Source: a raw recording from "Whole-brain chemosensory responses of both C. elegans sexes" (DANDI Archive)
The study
Adult C. elegans hermaphrodites and males were held in a microfluidic chip while food, pheromone, odour, salt, osmotic and toxic cues were flowed past the nose in random order, each for 15 s followed by 45 s of buffer. The collection was made to compare chemosensory responses across the brain between the sexes.

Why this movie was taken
It is one excerpt of one recording among many, not chosen for what it shows, so it may be uneventful. One adult male (20220329_m7; NeuroPAL strain with GCaMP6s in all neuronal nuclei) lies folded in a U-shaped trap. Left panel: whole field, head left (nose up), tail right, mid-body out of view; green is GCaMP6s (brighter with more calcium), magenta a calcium-insensitive red marker of neuronal nuclei. Right panel: the same head enlarged 2x, GCaMP6s alone in gray. Small specks along the body can be gut autofluorescence. Copper sulfate (10 mM, toxic cue) is delivered from 15.0 to 30.1 s, its first presentation in the recording; buffer flows before and after. The clip has 160 volumes over 59.77 s, each a maximum projection of 23 planes, so depth is lost and nuclei can overlap. Contrast is fixed; motion and bleaching are uncorrected. Pixels are 0.4 µm (left panel).

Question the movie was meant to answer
Does calcium in head or tail neuronal nuclei change in relation to the copper sulfate, and if so, where and when?

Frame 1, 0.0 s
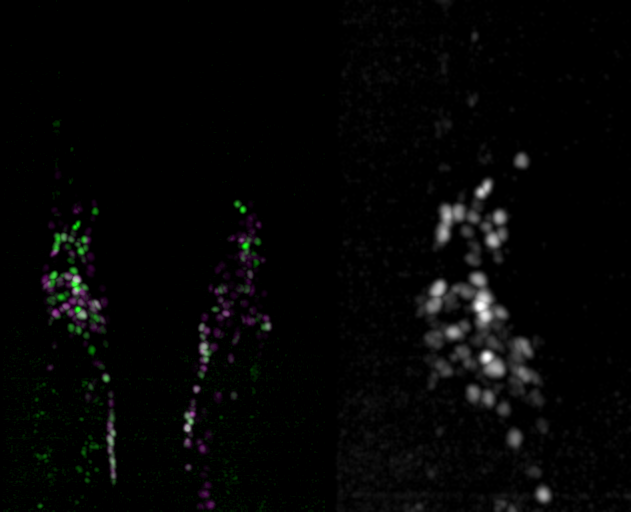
This is the nervous system of an adult male worm, with two dense groups of neurons linked by the ventral nerve cord. In the head, an anterior ganglion is separated by a nucleus-poor gap, probably where the nerve ring's neuropil runs, from the larger ganglia behind it. Motor neurons trail backward in single file along the cord. The tail is crowded too, as expected in males, whose ray and other copulatory circuits add many neurons.

In other work, copper is detected by ciliated amphid neurons, notably ASH and ADL, with endings at the nose and cell bodies behind the nerve ring. They excite interneurons such as AVA that drive backing away. Nuclear GCaMP6s should report such activity, slightly delayed and smoothed compared with calcium at the synapse or cilium.

The worm is now in buffer, 15 s before copper, so this is its baseline. The network is not uniformly silent: a few nuclei behind the gap are very bright, many neighbours are dim, and a few GCaMP-rich nuclei stand out in the tail, where the red marker otherwise dominates. One frame cannot tell ongoing activity from differences in GCaMP expression or overlapping nuclei; only changes within a nucleus over time can.

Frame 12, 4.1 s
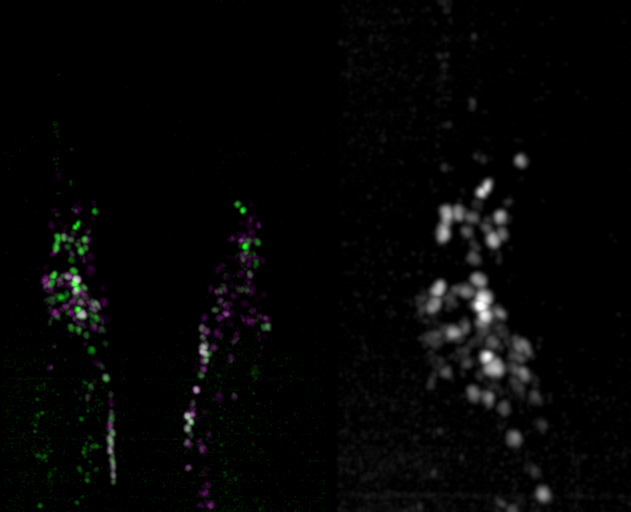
The head network stays at a steady baseline in buffer, with no clear calcium transient. The brightest nuclei behind the nucleus-poor gap keep their brightness and rank over these four seconds, and the anterior ganglion and the GCaMP-rich tail nuclei are similarly steady. GCaMP6s signals decay over roughly a second or more, so these bright cells are not caught at the end of a brief burst. They probably have either sustained calcium or simply more indicator, and steadiness alone cannot separate the two.

A few dim nuclei between the compact bright nucleus and one flank of the posterior ganglia do fade, by nearly half. Falling calcium would dim only the GCaMP6s, but their calcium-insensitive red marker falls with it, so the nuclei are leaving the imaged planes. Near the tail, one cord nucleus loses both signals while its neighbour gains both. Head and cord tissue are therefore probably settling together after a slight shift, rather than firing in a coordinated way.

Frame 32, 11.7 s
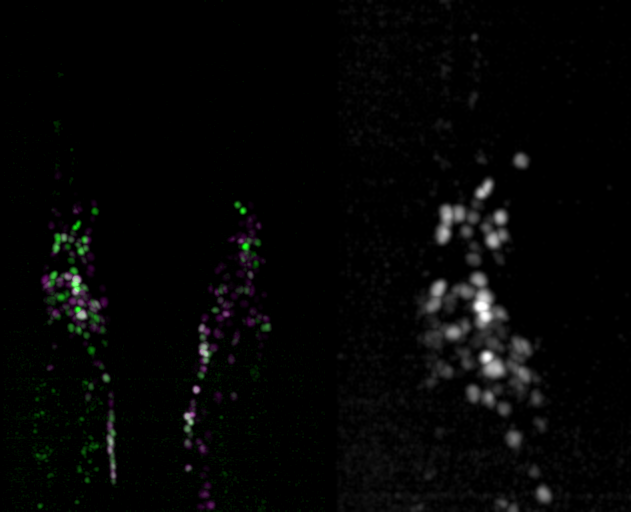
The male's nervous system is still at baseline in buffer, about three seconds before copper, and no nucleus in the head or tail makes a calcium change larger than the flicker between volumes. The brightest nuclei behind the nucleus-poor gap, the anterior ganglion and the GCaMP-rich tail nuclei all keep their relative brightness. The flank nuclei that had blurred look rounder again without a lasting gain in signal, which supports the earlier reading of slight tissue movement.

In other whole-brain recordings, immobilised worms often switch spontaneously between forward- and reverse-command states, with many neurons changing together over seconds to tens of seconds. No such broad switch is visible here, so a strong, widespread change soon after copper arrives would stand out. Small transients could still be missed where dim nuclei overlap, or in the brightest nuclei if they are near the top of the fixed display range.

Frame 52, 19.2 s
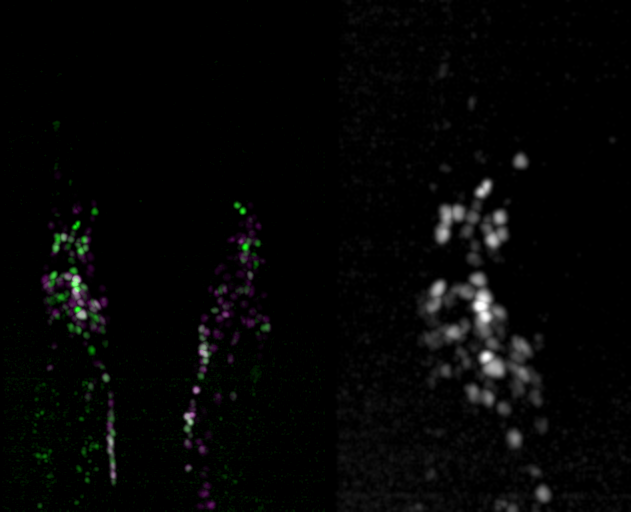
Copper has been flowing for about four seconds, yet the male's nervous system shows no clear, widespread calcium response. The brightest nuclei behind the nucleus-poor gap, the anterior ganglion, the ventral cord and the tail nuclei all stay close to their buffer levels.

The main local change is a patch just behind the brightest cluster. It begins to brighten at about 17 s, less than two seconds after copper starts, and its GCaMP6s more than doubles by 19.2 s. In other work, ASH cell bodies respond to copper within seconds (PMC2996360), so the timing is tempting. However, the calcium-insensitive red marker rises even more steeply, about threefold, so a nucleus most likely moves into the imaged planes. A nucleus on the posterior flank gains both signals in the same seconds, which fits a slow shift of head tissue.

Other males in this collection shift after the onset of salt or a weak odour, so the movement is probably not a specific reaction to copper. It could reflect the change of flow or a small body movement. Broad recruitment of the reversal circuit is not evident so far.

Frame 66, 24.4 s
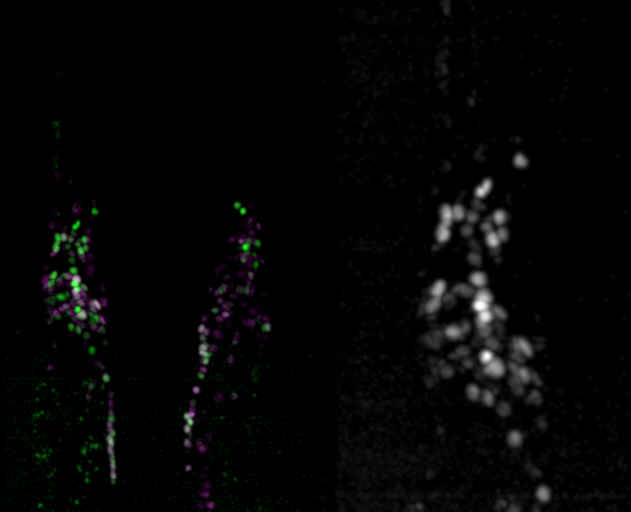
More than nine seconds into copper, the male's head and tail neurons still show no clear calcium response, but the tissue is visibly shifting around them. The brightest nuclei behind the nucleus-poor gap, the compact bright nucleus and the anterior ganglion keep their brightness and rank, so no command-like network has switched on.

One nucleus on the posterior flank is about half as bright again as before copper by 24.4 s, which alone would look like a slow calcium rise during the cue. Its red marker rises by a larger fraction, so movement into focus explains it better. The large nucleus beside the compact bright one begins a real decline, again in both signals. The patch behind the brightest cluster stops growing and keeps its red marker, which makes it a nucleus brought into view rather than a transient. From about 22 s, cord nuclei near the tail also begin to strengthen or weaken in both signals, so the shift is not confined to the head.

Sensory neurons may still have responded weakly among overlapping nuclei, without visibly recruiting a broad reversal network.

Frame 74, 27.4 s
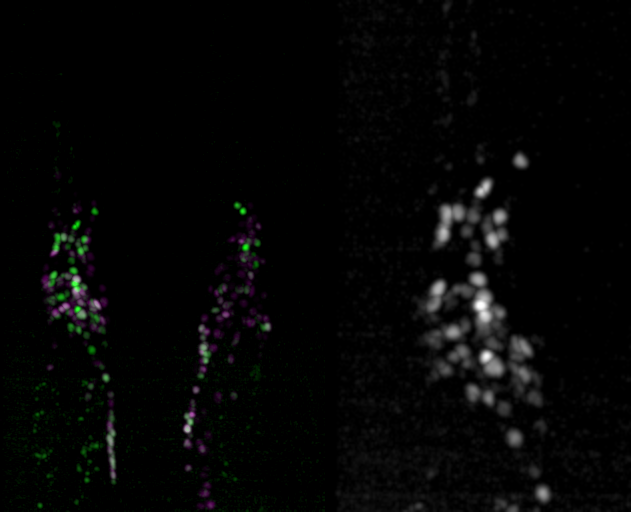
About twelve seconds into copper, the worm's tissue moves further while its nervous system still shows no broad calcium response. The brightest nuclei behind the nucleus-poor gap, the anterior ganglion and the main GCaMP-rich tail nuclei hold their levels, so the command-like switch looked for earlier has still not appeared.

The most conspicuous change is in the few dim nuclei between the compact bright nucleus and one flank of the posterior ganglia. They start to brighten at about 24 s and reach several times their pre-copper GCaMP6s level by 27.4 s. Their red marker climbs over the same seconds and by a similar factor, which calcium would not cause. The large nucleus beside the compact bright one keeps fading in both signals, and so does the front row of the posterior ganglia.

Cord nuclei near the tail follow the same time course, one gaining both signals while others lose them. Head and tail neurons share no simple reason to rise and fall in both markers at once, so a slow shift in depth of the whole worm, or of focus, is the best explanation.

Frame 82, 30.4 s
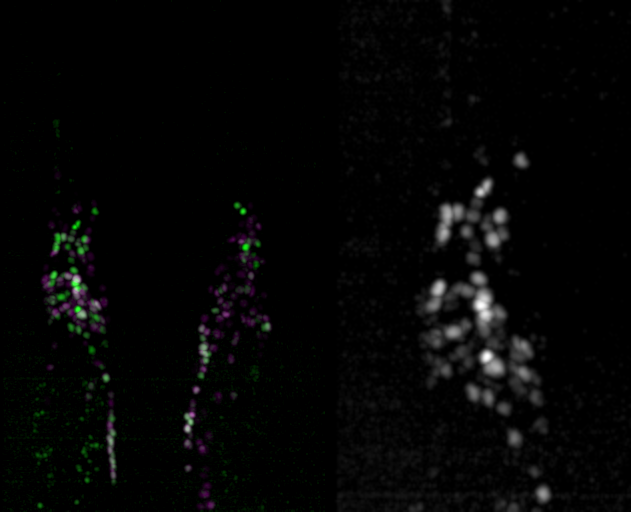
The worm's tissue begins to return to its earlier position before copper ends. The few dim nuclei beside the compact bright nucleus peak at about 28 s and then lose roughly half of their GCaMP6s by 30.4 s. On GCaMP6s alone this would pass for a weak calcium rise now decaying, at a speed the indicator could follow. However, the red marker in the same nuclei peaks and falls with it, so these neurons are moving out of the imaged planes and the episode is not good evidence for calcium.

The opposite changes reverse too: the large nucleus beside the compact bright one and the dimmed cord nuclei near the tail regain both signals. Head, cord and tail turn around together at about 28 s, two seconds before buffer returns, so the reversal was not triggered by copper removal.

The brightest head nuclei, the anterior ganglion and the main tail nuclei hold steady, and copper ends without visible broad recruitment. Only about 0.3 s of buffer has passed, too soon to judge an off-response.

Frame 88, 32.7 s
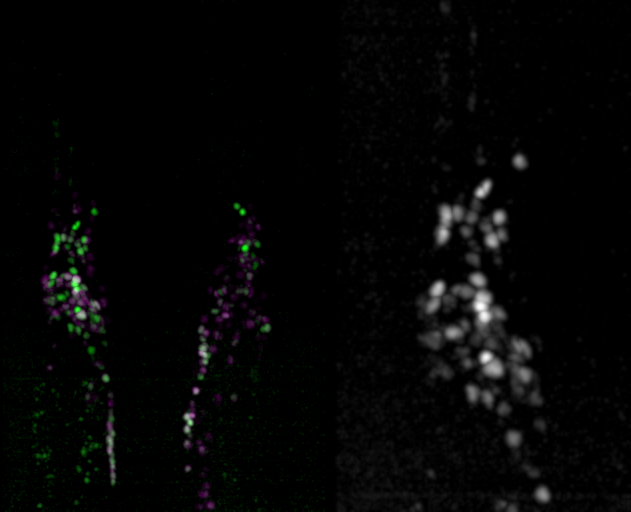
In the first 2.6 seconds after the return to buffer, the male's nervous system shows no broad off-response. The anterior ganglion, the compact bright nucleus of the posterior ganglia and the GCaMP-rich cord and tail nuclei keep their levels or continue back toward them, so copper removal has not visibly switched the network's state.

The tissue goes on returning toward its pre-copper arrangement. The large nucleus beside the compact bright one stays recovered while its red marker continues to rise, the posterior flank nucleus and the patch behind the brightest cluster fade in both signals, and the dim nuclei that faded late in copper do not rise again. The hindmost nucleus of the brightest cluster regains only about 5%, which brings it back to its earlier brightness and is not a new calcium rise.

At 32.7 s the head and tail step sideways together by about 0.2 µm. Such a sudden shared step points to the worm or the chip moving as a whole, perhaps with the change of flow, and not to a neural event.

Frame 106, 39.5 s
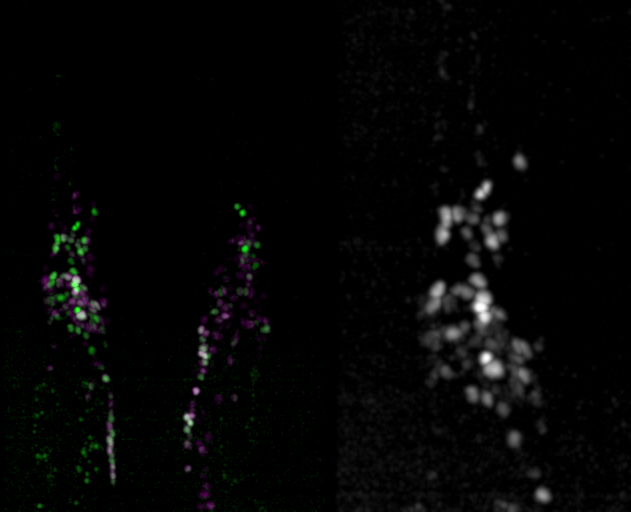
Nine seconds after copper ended, the male's nervous system is still near its baseline, with no delayed, network-wide off-response. The anterior ganglion, the compact bright nucleus and the main GCaMP-rich tail nuclei hold their levels. The hindmost nucleus of the brightest cluster also stays level within a few percent, with its red marker unchanged, so no neuron there makes a rise and decay after copper.

The changes that do occur complete the tissue's return. The patch behind the brightest cluster, the dim nuclei beside the compact bright nucleus and the posterior flank nucleus fall back toward their pre-copper levels, while the large nucleus and the dimmed cord nuclei near the tail come back up. Each of these cells changes its GCaMP6s and its red marker together. Recovery over several seconds could resemble a network relaxing after a noxious cue, but here it belongs to the position of the nuclei and not to their calcium.

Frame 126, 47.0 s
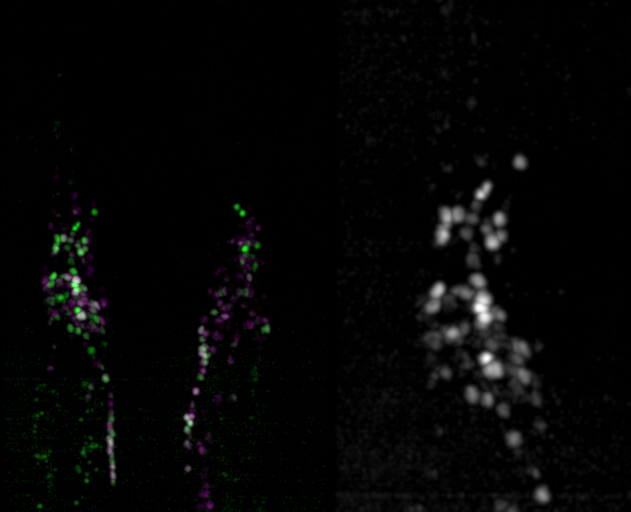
The male's nervous system stays at its buffer baseline through the 17th second after copper, with no late or spontaneous switch in network state. The anterior ganglion, the brightest cluster, and the compact bright nucleus hold their levels, and the main tail nuclei are close to theirs. Any slow after-effect of copper on command or motor neurons is therefore too small to see here.

The posterior flank nucleus that brightened during copper does so again, more weakly: it gains about 15% from about 41 s, is highest at 42–45 s and is back by 47 s. Its red marker rises and falls with it, and by a larger fraction. A copper-evoked neuron would have no reason to repeat its rise in buffer with the calcium-insensitive marker following, so this is a second small movement, which weakens any copper reading of the first. Cord nuclei near the tail also lose a little of both signals.

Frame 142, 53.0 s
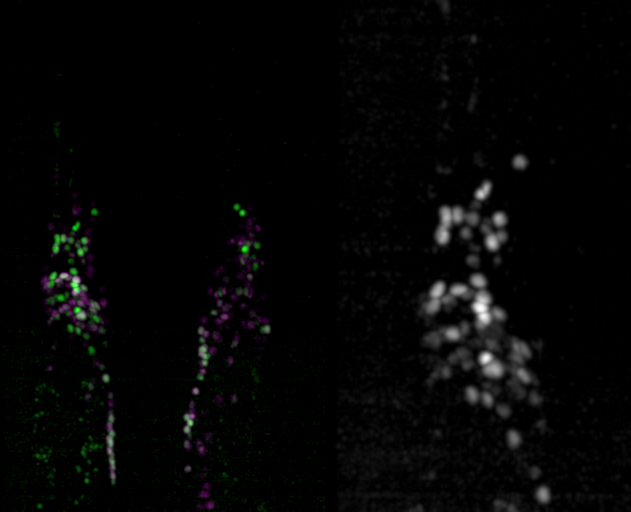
The worm's tissue probably starts another slow shift, and one nucleus in the front row of the posterior head ganglia shows it most clearly. This nucleus, in the arc between the flank pair and the brightest cluster, is dim until about 50 s, then more than doubles its GCaMP6s by 53.0 s. A rise over about two to three seconds would suit calcium in a nucleus, and spontaneous activity is common in whole-brain recordings. However, its red marker also more than doubles with the same time course, so a nucleus entering the imaged planes is the better reading.

The dim nuclei beside the compact bright nucleus begin to strengthen, and the large nucleus there and some cord nuclei near the tail begin to weaken, all in both signals. As during copper, head and tail change together, so this is again a shift of the whole worm or of focus. It begins about 20 s after copper ended, in steady buffer.

The brightest cluster, the anterior ganglion and the main tail nuclei hold their levels, with no sign of a change in command state.

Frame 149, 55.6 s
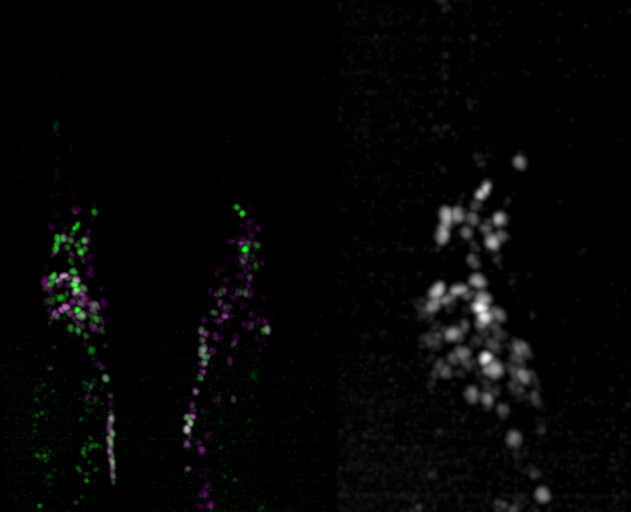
The worm's tissue moves back into much the same arrangement it had late in copper, now with no copper present. The dim nuclei between the compact bright nucleus and one flank of the posterior ganglia roughly double their GCaMP6s between 53 and 55.6 s, and their red marker rises with it until it reaches the top of its display range. They are the nuclei that rose and faded during copper. Their return some 24 s into buffer, again with the calcium-insensitive marker, shows that neither copper nor calcium is needed to explain the first episode.

The large nucleus beside the compact one fades again in both signals, and cord nuclei near the tail change as they did late in copper. The front-row nucleus stays at its raised level in both signals, neither growing nor decaying as a transient would.

The compact nucleus, most of the brightest cluster, the anterior ganglion and the main tail nuclei remain near their levels, so there is still no network-wide switch.

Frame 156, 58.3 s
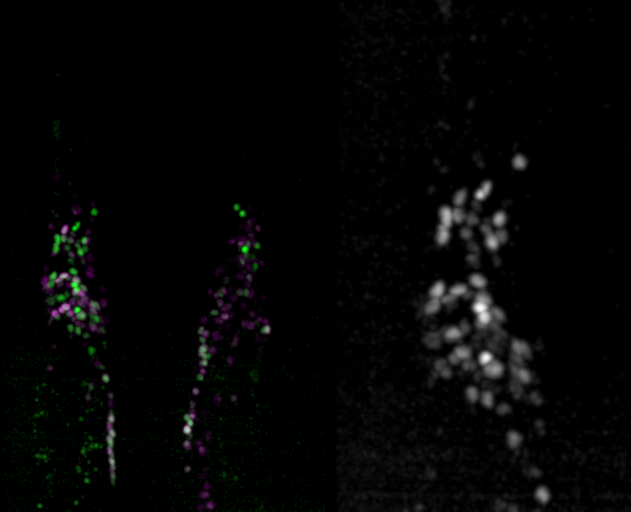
The worm's head moves further here; no new neuron is switching on. An anterior-ganglion nucleus that was invisible at 55.6 s gains red marker from about 56.4 s and GCaMP6s from about 56.8 s, and both climb until about 58.3 s. Calcium alone would not bring up the red marker, so the nucleus is entering the imaged planes over some two seconds.

The dim posterior nuclei continue to strengthen, and cord nuclei near the tail keep changing in both signals. A pharyngeal contraction alone would not explain a shift that reaches the tail, so movement of the whole worm, or of focus, is more likely. Yet this anterior nucleus did not appear when the posterior ganglia shifted during copper, so the head probably also tilts or deforms slightly, which a muscle contraction could do.

The compact nucleus and most of the anterior ganglion stay near their levels and the brightest cluster dims only modestly, so 28 s after copper there is still no visible network-wide response, though weak responses in overlapping sensory neurons remain possible.

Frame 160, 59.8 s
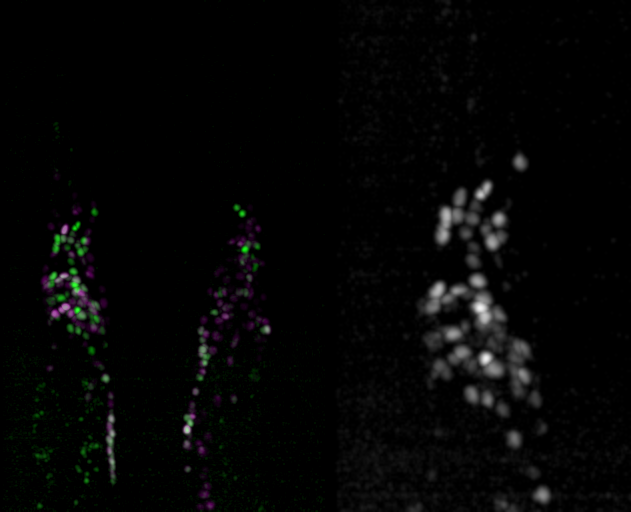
The male's nervous system ends the clip near its buffer baseline, nearly 30 s after copper ended. The anterior ganglion and the compact nucleus are only slightly dimmer than at the start, as gradual bleaching could cause. The tissue stays displaced: the newly visible anterior nucleus and the dim posterior nuclei remain bright in both markers, while the large posterior nucleus and several cord nuclei near the tail remain weak in both.

Over the whole minute, no head or tail nucleus shows a clear calcium change tied to copper onset or removal. The nuclei that changed during copper did so with their red marker, together in head, cord and tail, and much the same arrangement is present at the start and end of the clip in buffer. This argues against broad recruitment of the reversal network, but not against copper sensing: ASH or other amphid neurons could have responded weakly beneath brighter, overlapping nuclei, or within the movement itself. Motion-corrected traces of identified neurons in the full volumes, over repeated presentations, would be needed to test that.

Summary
The male's nervous system shows no clear calcium response to copper; most visible changes come from slow movement of the tissue. In other work, copper is sensed by amphid neurons such as ASH (PMC8045692), which drive reversal interneurons such as AVA; nuclear GCaMP6s would report that activity with some delay and smoothing. In buffer (0–15 s), the bright head nuclei, anterior ganglion and main tail nuclei are stable while dim nuclei settle. From about 17 s, just after copper starts, a patch behind the brightest cluster brightens, then a posterior flank nucleus; dim posterior nuclei rise from 24 s, peak near 28 s and fade before copper ends at 30.1 s. Each does so with its calcium-insensitive red marker, and cord and tail nuclei change in step. The tissue returns after copper, with a sideways step of head and tail at 32.7 s. From about 50 s, in buffer, a similar shift recurs, and an anterior nucleus enters view at 56.4–58.3 s. No network-wide switch appears.

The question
The movie answers this only partly. No head or tail nucleus shows a clear calcium change tied to copper. Across nuclei, the change in GCaMP6s late in copper follows the change in red marker closely (correlation about 0.8 in the head, 0.9 in the tail). In the 17 head and 8 tail nuclei whose red marker stayed steady, GCaMP6s stayed within about 20% of baseline during copper and just after it. The arrangement seen near 28 s is also present, in part, at 0 s and again after 53 s, so it does not need copper. A strong, widespread response is therefore unlikely. In other work, copper lowers calcium in the tail's phasmid neurons and its removal raises it (PMC5307315); no such pair of changes is evident here, although the cue flowed past the nose and these cells are not identified. A small sensory response could be hidden by overlap, near-saturated brightness or the movement, which happens to span the copper period. One presentation cannot show whether the worm sensed copper.

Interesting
1. Head, cord and tail nuclei rise or fall together in both markers, peaking near 28 s and again at the end. A slow shift in depth of the whole worm or of focus is likely (high confidence in movement, low in its cause). Other males in this collection given copper, salt or a weak odour also shift after the cue begins, so flow is one possible cause and a small evoked body movement another. Buffer-to-buffer switches, and following fixed beads in the chip alongside the worm, would separate these.

2. An anterior-ganglion nucleus enters view with its red marker at 56.4–58.3 s and remains at 59.8 s, although the shift during copper did not reveal it. The head probably also tilted or deformed (moderate confidence), perhaps through muscle contraction, which is a guess. Tracking red nuclei in the full volumes, alongside muscle calcium or a paralytic control, would test this.

3. A few tail nuclei are rich in GCaMP while most neighbours are dominated by red marker, and they stay so throughout. The pattern is clear, but its cause is not: sustained calcium in particular male tail neurons, or unequal expression. NeuroPAL identification, comparison across males, and silencing or a calcium-independent measure of GCaMP abundance would distinguish them.

